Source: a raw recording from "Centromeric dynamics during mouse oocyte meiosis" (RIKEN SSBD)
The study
Confocal time-lapses of mouse oocytes in meiosis, concerning SUMO, PIAS ligases, Sgo2 and PP2A at centromeres, and centromeric cohesion.

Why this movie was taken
It is one of several recordings of oocytes expressing mNeonGreen-PIAS(dn)-Rec8f-CENP-C, a dominant-negative PIAS tethered to kinetochores through what is, by its name, a cleavable Rec8 fragment. A companion set uses a fragment named as non-cleavable (nc). Left panel: fluorescence, a maximum projection of 10 planes 2.6 µm apart; green is mNeonGreen on the fusion, magenta is H2B-mCherry (chromosomes). Right panel: transmitted light, middle plane only. Field 30 µm, 0.119 µm per pixel; 147 frames about 6.02 min apart, 0 to 879 min. The stage at the first frame and any treatment times are not recorded. Jumps of the whole field are probably the microscope re-centring on the chromosomes. Images are smoothed, gamma 0.8, with one fixed contrast per channel, so a weak channel can show mostly background; bleaching is uncorrected. Eight frames are missing and black. The projection hides depth. Nobody chose this recording for what it shows, so it may be uneventful.

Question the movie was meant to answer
Not stated in the record; presumably, how do the chromosomes and the tethered fusion behave over time in an oocyte carrying the version named as cleavable?

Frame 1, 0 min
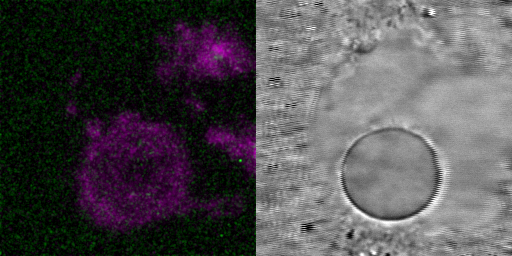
This is a fully grown mouse oocyte still in prophase I, before germinal vesicle breakdown. Its large nucleus is smooth and clear against the granular cytoplasm and holds one round nucleolus about 11 µm across. H2B-mCherry marks chromatin wrapped around that nucleolus, with further clumps and strands elsewhere in the nucleus. The rim resembles the surrounded-nucleolus arrangement, which in other work goes with transcriptional silencing and competence to mature. Homologues should be paired as bivalents but are too decondensed to tell apart.

Normally, on resumption, the envelope breaks down, bivalents condense, and a spindle forms without centrosomes and captures the kinetochores. At anaphase I, separase cleaves Rec8 cohesin along the arms, while Sgo2-PP2A keeps centromeric Rec8 dephosphorylated and uncut, holding sisters together until meiosis II.

The fusion uses CENP-C to place dominant-negative PIAS, presumably opposing local SUMO ligation, at kinetochores. If the Rec8 fragment works as a separase site, the PIAS part should be released at anaphase I; whether mNeonGreen leaves with it depends on which side of the cut it lies, which the record does not say.

For now mNeonGreen shows no convincing centromeric foci above noise, so the fusion is probably still scarce, too dim or dispersed.

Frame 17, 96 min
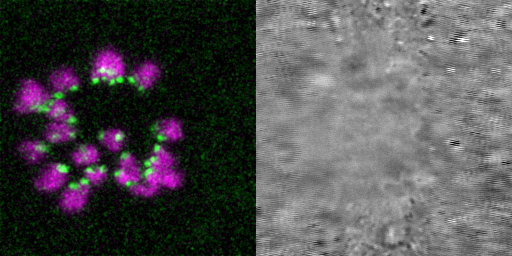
The oocyte has resumed meiosis and moved into prometaphase I. The nucleolus is gone by 12 min and the clear nuclear outline by 18 min, as the perinucleolar H2B rim collapses into clumps, so the nuclear envelope probably broke down just after recording began, as Cdk1 activity rose. A fine outline bounds a granule-free zone around the chromosomes at 42 to 60 min; it may be leftover envelope or other membrane. Condensing chromosomes gather by 30 to 42 min into a mass about 14 µm across, then from 48 min individualise and spread outward to about 20 µm by 96 min.

mNeonGreen foci emerge within the chromatin at 18 min and sharpen into discrete spots, so the fusion now loads visibly at centromeres; nuclear entry at breakdown, new synthesis or centromere compaction could each explain the timing. Relative to H2B, the signal peaks near 48 min and has dipped by about a fifth by 96 min. The foci mostly face the chromosome-free centre while the arms point outward, as expected for telocentric mouse bivalents. In other work, a growing microtubule ball pushes chromosomes outward before bipolarity. Microtubules are unlabelled, but one probably occupies the gap. No homologue separation is evident.

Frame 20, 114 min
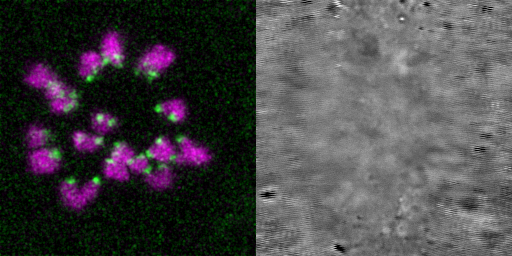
The oocyte is still in prometaphase I, and its bivalents are resolving into separate bodies while keeping the hollow arrangement. Over 18 min the set widens only slightly, from about 20 to 22 µm, with no sign of a metaphase plate. Chromosomes change neighbours between frames, so they are mobile, though depth and rotation blur individual tracks. The few over the middle probably lie on the near or far side of a shell.

Individual bivalents are now easier to read. One at the edge has become a V whose arms meet outward and whose two mNeonGreen-marked ends, about 3 µm apart, point inward. This fits homologues still joined, presumably by a chiasma held by arm cohesion, with each sister-centromere pair close together. Both centromeres facing the same side suggests that this bivalent is not yet bioriented; in other work, early attachments are often lateral and unstable.

The fusion stays at centromeres, but its signal relative to H2B slips by roughly another fifth. That is long before separase should act, so bleaching, turnover or depth is more likely than cleavage; single foci also fade and return.

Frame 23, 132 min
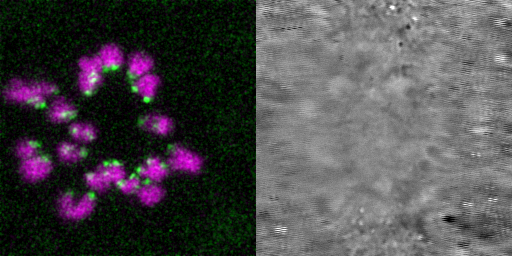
The oocyte remains in prometaphase I, with bivalents still rearranging around the hollow centre instead of congressing to a plate. The set stays about 21 to 24 µm across, so its outward spread has nearly levelled off. Movement within it is local: the two bivalents that lay over the centre shift about 2 µm toward one side, opening the gap, while another group resolves outward from a neighbour. This fits a growing microtubule ball pushing and sliding chromosomes over its surface, though rotation of a shell seen in projection could produce some of it.

Most mNeonGreen-marked centromeres still face the gap; one cluster now lines up several foci along its inner edge. The V-shaped bivalent keeps its two marked ends inward throughout, so its homologues stay linked and it still shows no biorientation. One rounded body becomes two touching lobes by 132 min, probably overlapping bivalents coming apart in view or one bivalent turning, since anaphase normally comes hours later. The fusion stays on the centromeres, with only a slight further dimming relative to chromatin.

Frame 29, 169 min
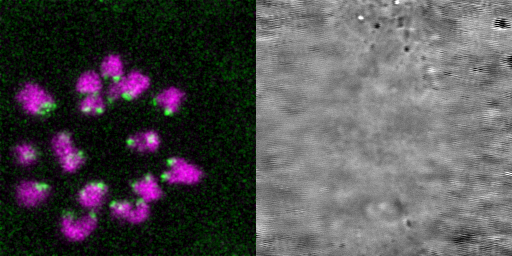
The oocyte is still in prometaphase I. Its bivalents keep sliding over what is probably the surface of a microtubule mass, without forming a plate. The set stays about 22 µm across while neighbours reshuffle: of three bivalents near the centre, one moves 3 to 4 µm to join an adjacent group by 163 min, and the other two meet by 151 min. Such local, uncoordinated movement fits transient, mostly lateral attachments, though a slowly turning shell would add to it.

The two touching lobes noted earlier are now nearly 5 µm apart, each with mNeonGreen foci. This favours two overlapping bivalents drifting apart, though a separated homologue pair cannot be excluded.

A second U-shaped bivalent now shows both marked ends facing inward. In another, from 144 min, one centromere points inward while the other lies over the chromatin, about 2 µm away; it may be turning, but depth is hidden. The fusion remains at centromeres, but relative to H2B it is now only about half as bright as at 48 min. The fall is gradual and bleaching is uncorrected, so it need not mean that fusion is leaving.

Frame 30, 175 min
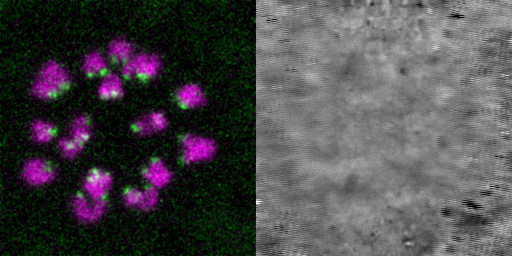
The oocyte remains in prometaphase I, with bivalents sliding independently and no plate forming. Most of the apparent movement is a shared shift, either re-centring or whole-set drift, and the ring stays about 22 to 23 µm across. Against that shift, one outlying bivalent moves nearly 2 µm away from its neighbouring cluster, two inner bivalents separate by about 1 µm, and another closes on its V-shaped neighbour. Such uncoordinated steps within 6 min fit transient contacts with a microtubule mass that is not yet bipolar, although movement in depth could contribute.

As the two inner bivalents part, the outer one shows two mNeonGreen-marked centromeres side by side, facing inward. A large body at the edge has its clustered foci resolve into two groups about 2 µm apart, again inward, suggesting rotation or better-resolved homologous centromeres. The bivalent with one centromere inward and one over chromatin keeps that arrangement, so any turn is incomplete. Weaker single foci probably reflect focus; the fusion is not being lost generally.

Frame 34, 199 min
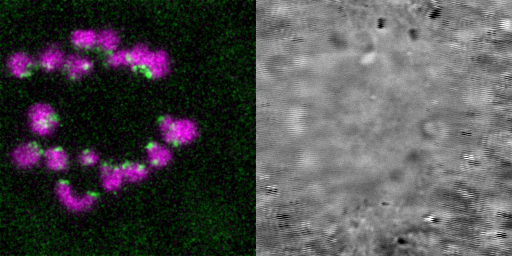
The bivalents are now organising into a ring around an emptied centre, more coordinated than the earlier local sliding. The bivalent that lay near the middle moves to the edge by 187 min. By 199 min most chromosomes form two facing arcs around a gap about 8 by 12 µm, while the set stays about 21 to 22 µm across. In other mouse oocytes, chromosomes form such a prometaphase belt around the elongating microtubule mass before moving into the spindle; this is probably one, seen obliquely.

The arcs are not separating homologues: mNeonGreen-marked centromeres still face the gap, whereas in anaphase they would lead outward. The V-shaped bivalent opens from about 3 to 4 µm between its marked ends but stays joined. The former central bivalent elongates along the ring, its centromeres about 2.7 µm apart at 181 min and 4 µm at 187 min, at opposite ends. That suggests tension and perhaps early biorientation, although turning into the image plane would look similar. By 199 min it probably overlaps a neighbour. The fusion remains at centromeres.

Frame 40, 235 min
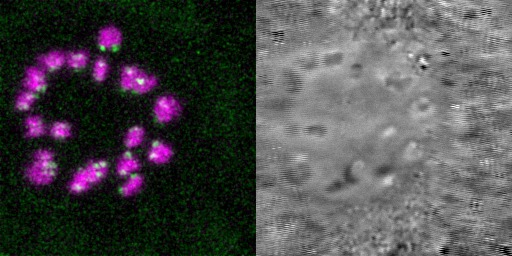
The prometaphase belt now reads as a nearly closed ring. Between 205 and 217 min the bivalents fill the open ends between the two arcs, and from 217 min they surround a gap about 10 to 12 µm wide; the ring itself is about 19 to 20 µm across. Bivalents may be spreading around the microtubule mass, the belt may be turning end-on, or both. The centre stays clear of granules, as expected for a spindle-like mass that excludes organelles.

More mNeonGreen-marked centromeres now overlie their chromatin instead of lining the gap. If the spindle axis points toward the viewer, biorienting bivalents would look like this, but the projection cannot show it. Attachment remains uneven: one bivalent outside the ring keeps both marked ends inward at 235 min, and a small body moves inward after 223 min.

About 16 bodies are visible, several probably overlapping, compatible with 20 intact bivalents. The earlier V-shaped bivalent is lost among neighbours after 211 min. The fusion remains at centromeres.

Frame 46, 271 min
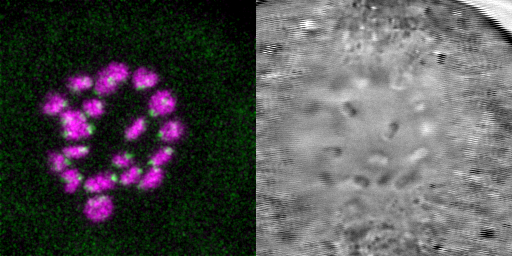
The bivalents are drawing together and starting to enter the centre of the belt, apparently early congression. Without its outlier, the ring narrows steadily from about 20 to 16 µm, and the bivalent formerly outside it rejoins by 253 min. Another stays outside and moves around the rim, perhaps as the set turns. Smaller bivalents sit inside the ring from 241 to 247 min. One elongates, with mNeonGreen-marked centromeres near both ends by 253 to 265 min, suggesting tension from opposite poles.

Biorientation is still incomplete: inner bivalents keep changing tilt, and by 271 min many centromeres again face the gap. That weakens my earlier reading of end-on biorientation around the ring. About 18 bodies, two large enough to be pairs, fit 20 intact bivalents. The fusion remains centromeric, as expected before separase acts.

The oocyte edge enters view about 3 µm nearer the set; this could be early spindle drift or the oocyte turning.

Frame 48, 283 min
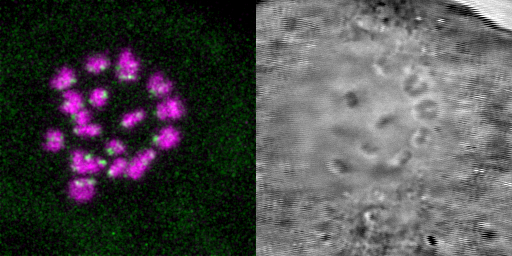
The oocyte is still in prometaphase I, with congression incomplete. The narrowing seen until 271 min has paused, and the set stays about 17 by 18 µm apart from a shared shift that may partly be re-centring. Three smaller bivalents remain inside the ring without gathering into a plate, so entry and alignment are probably separate steps.

Two inner bivalents now show mNeonGreen-marked centromeres at opposite ends. One keeps this arrangement at 277 and 283 min, about 2 µm apart; in the elongated one, both ends are clear only at 283 min, as its axis tilts. Opposing pull would explain both, but their axes are not parallel, so stable biorientation on one spindle axis is unproven.

A bivalent on the ring's edge moves from about 2.5 to 4 µm from its neighbour, and the outlier still has two centromeres facing inward. The fusion remains centromeric. The distance to the oocyte edge grows and then shrinks, so the earlier hint of spindle drift is not supported.

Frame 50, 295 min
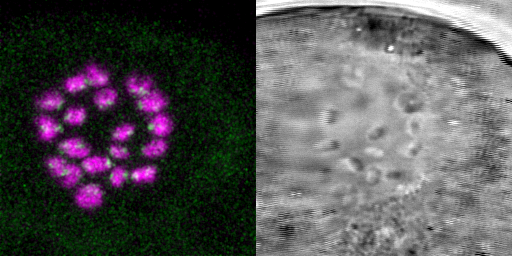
The oocyte is still in prometaphase I, with bivalents spacing out around the ring but not forming a plate. The set stays about 16 by 17 µm, and the oocyte edge comes into view along with the shared shift, so there is no sign of spindle drift.

An elongated body on the rim resolves into two bodies about 3 µm apart. Another becomes two lobes at 289 min, and its inner one lies nearly 3 µm inward by 295 min. About 19 bodies are now visible, which favours overlapping bivalents coming apart rather than homologues separating.

Inside, the elongated bivalent and a smaller one approach steadily, from nearly 4 to about 2 µm, possibly early gathering. The elongated one keeps mNeonGreen-marked centromeres at both ends, and a rim bivalent now shows them on opposite sides, consistent with opposing pull. Their axes still differ, and many other centromeres face inward, so biorientation remains partial. The outlier loses its clear inward-facing pair, probably by turning. The fusion otherwise remains centromeric.

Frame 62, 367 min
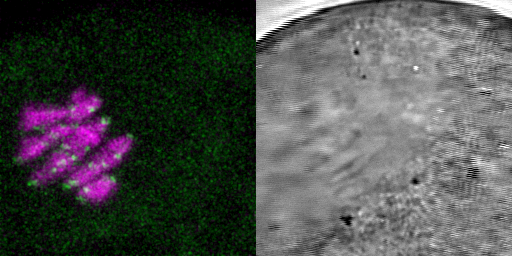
The oocyte has moved from the prometaphase belt to widespread biorientation. Inner bivalents lengthen along one axis by 307 min, the gap fills by 331 min, and by 343 min most bivalents lie parallel, many with mNeonGreen-marked centromeres at their ends. Clear single ones stretch from about 3 to 5 µm, as expected when opposite poles pull homologues still tied by chiasmata; longer bodies with mid-length foci are probably overlaps. A belt turning into the image plane would also close the gap and lengthen bivalents, so both may contribute.

This resembles late prometaphase or early metaphase I, but the plate is loose: bivalents remain staggered along the axis. The outlier touches the set by 343 min, stays rounded to 355 min and shows marked centromeres on opposite sides by 367 min, so it was probably among the last to biorient. The shared axis turns by about 20°, with either the spindle or the whole oocyte rotating.

Homologues have not separated and the fusion stays on centromeres, though its signal relative to H2B falls by about a quarter. With bleaching uncorrected and no homologue separating, this slow fading is not evidence of separase activity.

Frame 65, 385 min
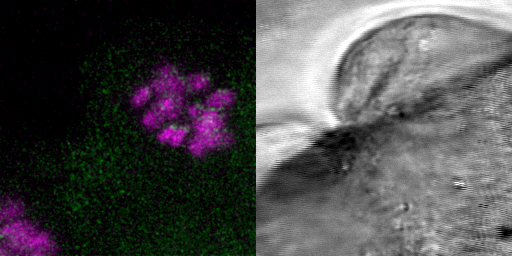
The oocyte has entered anaphase I. At 367 and 373 min most bivalents still lie parallel and stretched; by 379 min they have given way to many shorter bodies, and the set lengthens along the shared axis from about 14 to 21 µm. Several leading bodies carry mNeonGreen-marked centromeres at their outward tips, as expected when separase cuts arm cohesin and kinetochores pull homologues apart. No tight plate formed first. The axis runs roughly along the nearest visible cortex, about 14 µm away, so the spindle was not pointing at that stretch of surface.

By 385 min two chromosome sets lie at least 24 µm apart along that axis, one leaving the field. The other sits at the base of a bulge about 20 µm wide, either a polar body starting to form or a brief distortion of the cortex. In other mouse oocytes the cortex protrudes only after anaphase starts (PMC6168559). The bulge's start may have been missed, since the field shifted toward it.

Centromeric foci weaken and smear at 379 min, and few stand out at 385 min. The total fusion signal per chromatin hardly changes, however, so this reads mainly as spreading, movement and optics; abrupt separase release is not shown.

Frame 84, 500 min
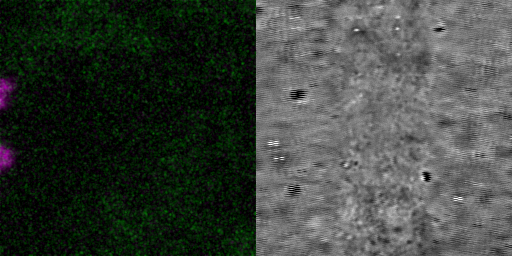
The oocyte appears to pass from anaphase I into meiosis II. The followed chromosome set keeps its tapered shape from 391 to 433 min as it compacts into a mass about 11 by 7 µm, as expected late in meiosis I when chromosomes cluster without full interphase. It rounds up by 439 min and opens into distinct bodies by 464 min, suggesting prometaphase II. Its total H2B signal holds steady from 415 to 464 min, so this is the same set throughout. No nucleus is evident.

The lobe over this set grows from about 28 µm wide at 397 min to wider than the field at 409 min, with an arc as broad as the whole oocyte's. That is too large for an ordinary first polar body: either the division was nearly equal or the main oocyte rolled into view. A cleft beside the set shifts past it by 439 min, so which daughter holds the set is unclear.

The mNeonGreen foci are faintest near 397 min, return from about 409 min and peak near 439 min, when signal per chromatin nearly doubles, then fade again by 458 min. Tight clustering, reloading, new synthesis or uncut fusion could explain the return. By 500 min nearly all chromatin has left the field, so absent foci are uninformative.

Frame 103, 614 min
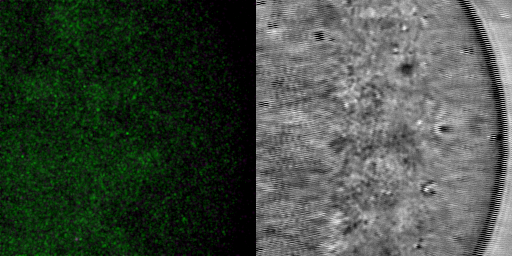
The oocyte's meiotic progress can no longer be followed. H2B-marked chromatin, last seen as two fragments at the field's margin, is gone by 518 min and does not return. The oocyte edge then enters from the opposite side at 554 min and moves slowly inward by 614 min. The view has probably moved further from the chromosomes, with the tracking lost or the oocyte shifting, so their disappearance is not evidence of decondensation or degeneration.

The edge forms one smooth arc with a radius of roughly 30 µm, which supports the earlier view that this is the main oocyte, not the polar body. Its cytoplasm shows no collapse or fragmentation.

The mNeonGreen channel holds only diffuse signal, slightly stronger from 554 min and fading toward the edge, where curvature leaves less cytoplasm in the projection. Released or newly made fusion could contribute, but so could autofluorescence and imaging depth. Without centromeres in view, neither retention nor release can be judged.

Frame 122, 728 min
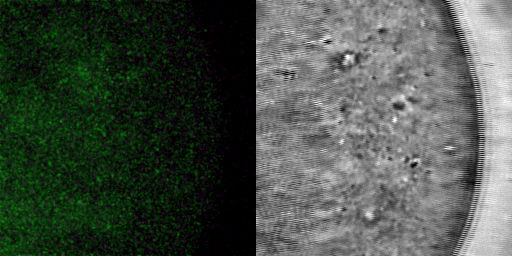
The oocyte stays intact while its meiotic stage remains hidden. No H2B-marked chromatin comes back into view, so metaphase II arrest, a failed second division and any other outcome are equally untested here.

The cell edge keeps its smooth curve and moves inward by only about 3 µm overall. Its widest point shifts along the rim by 692 min and largely returns by 710 min, which suggests drift or slight rolling of the whole oocyte, or field movement, rather than shrinkage. No cleft or bulge forms on this stretch of cortex, though a polar body could lie elsewhere.

The cytoplasm remains granular, and its larger inclusions change position between frames. They are probably vesicles or lipid-rich bodies, moved by cytoplasmic mixing or carried in and out of the focal plane. A smoother zone a few micrometres deep persists under the cortex; fewer organelles or edge optics could explain it.

The mNeonGreen signal is still diffuse, with faint shifting patches and no foci, so it says nothing about fusion at centromeres.

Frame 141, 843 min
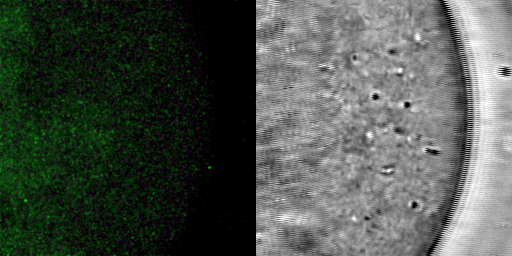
The oocyte stays intact, still with no H2B-marked chromatin in view, so its stage at roughly 14 hours remains untested. Its edge sits only about 1 to 1.5 µm further inward and shows no cleft, blebbing or collapse. The rim's widest point wanders back and forth over about 7 µm, with no lasting trend. From 801 min a particle just outside the cell keeps step with it, holding a nearly constant distance along the rim, so the whole oocyte or the field is moving and the cortex is not reshaping.

Round inclusions, probably vesicles or lipid-rich bodies, keep changing position within the granular cytoplasm; cytoplasmic mixing and focus changes cannot be separated at this sampling.

mNeonGreen remains diffuse, fading toward the rim. Isolated bright specks come and go in every frame, including one clearly outside the oocyte at 777 min, and they do not persist from frame to frame. They are best read as noise, and without chromatin in view they say nothing about fusion at centromeres.

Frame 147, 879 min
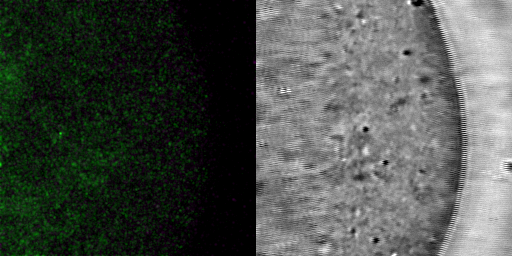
The oocyte remains intact to the end of the recording, still with no H2B-marked chromatin in view, so its meiotic outcome stays unknown. Its edge keeps a smooth curve, with no cleft or blebbing. At 873 min the rim's dark band thins, its outer halo fades and its widest point shifts by a few micrometres, while a particle outside the cell, if it is the same one, lies about 9 µm further along the rim. This probably reflects a change of focal plane or rolling of the oocyte, because such an abrupt change does not look like gradual cortical remodelling. Inclusions keep changing position, but this sampling does not separate cytoplasmic mixing from focus changes.

mNeonGreen stays diffuse. Brief specks still appear, including one outside the rim at 879 min, so they are probably noise and not fusion-bearing structures.

Overall, the fusion marked centromeres through meiosis I while fading steadily relative to chromatin, and it was still detectable on chromosomes after anaphase. Whether any of that fading was cleavage, and whether centromeric cohesion held afterwards, remains unresolved.

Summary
Meiosis I separates homologues: arm cohesion holds bivalents together under spindle pull until separase cuts Rec8, while protected centromeric cohesion keeps sisters paired. This oocyte began in prophase I, with chromatin around its nucleolus (0 min). The nucleolus was gone by 12 min and the nuclear outline by 18 min, when mNeonGreen foci appeared in the chromatin. Condensed bivalents spread around a chromosome-free centre with most centromeres facing inward (96–175 min), probably over an unlabelled microtubule mass. They then formed a prometaphase belt (199–235 min) that narrowed as smaller bivalents entered it (241–271 min). From 307 to 367 min most bivalents became parallel and stretched, indicating widespread biorientation, but the plate stayed loose. Anaphase I began by about 379 min, and by 385 min two sets lay at least 24 µm apart. The followed set compacted (391–433 min) and reopened into bodies (464 min), suggesting meiosis II entry. Chromatin left view by 512 min; the oocyte stayed intact to 879 min.

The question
The movie answers this partly. The fusion marks centromeres from about 18 min until anaphase, but its signal relative to H2B peaks near 48 min and has fallen about threefold by 367 min. Four companion oocytes, two cleavable and two non-cleavable, fade comparably before dividing, so this is not specific to the cleavable version; bleaching or turnover is likely. Tethering did not prevent widespread biorientation (343–367 min) or anaphase I (379–385 min). At 379–385 min the foci weaken and smear while fusion per chromatin hardly changes, so abrupt release is not shown. Signal per chromatin then nearly doubles by 439 min and falls back by 464 min. By 500 min only fragments remain at the field's margin, so sister cohesion in meiosis II cannot be judged.

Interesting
First, anaphase began about 6 h after probable envelope breakdown, without a tight plate. In another study, anaphase and polar body extrusion came 7–9 h after breakdown (PMC6168559). Two non-cleavable companions divided at about the same recording time (361 and 373 min), so nothing links the timing to cleavage; strain, culture or the tethered PIAS(dn) itself could each contribute. I am confident of the loose plate in projection, not of the cause. Test: compare mNeonGreen-CENP-C controls, with labelled spindles and Mad2.

Second, the anaphase axis lay roughly along the nearest visible cortex, and the lobe over one chromosome set grew wider than the 30 µm field (409 min), with a curve as broad as the oocyte's. The first division may have been unusually equal, or the oocyte rolled. Confidence is low to moderate, because the whole cell was never in view. Test: wide-field imaging with tubulin and actin labels, measuring both daughters.

Third, the fusion signal rose on the compacted chromosomes after anaphase and then faded. Signal per chromatin rose two- to threefold in two non-cleavable companions and by up to about twofold in two cleavable ones; later the two non-cleavable oocytes kept about three-quarters or more of their pre-anaphase value, while the cleavable ones kept about a fifth and two-thirds. That direction would fit separase releasing the labelled part, but the numbers are small and depth and bleaching are uncorrected. Confidence is low. Test: label both sides of the cleavage site, block translation after anaphase, and compare enough oocytes of each version.

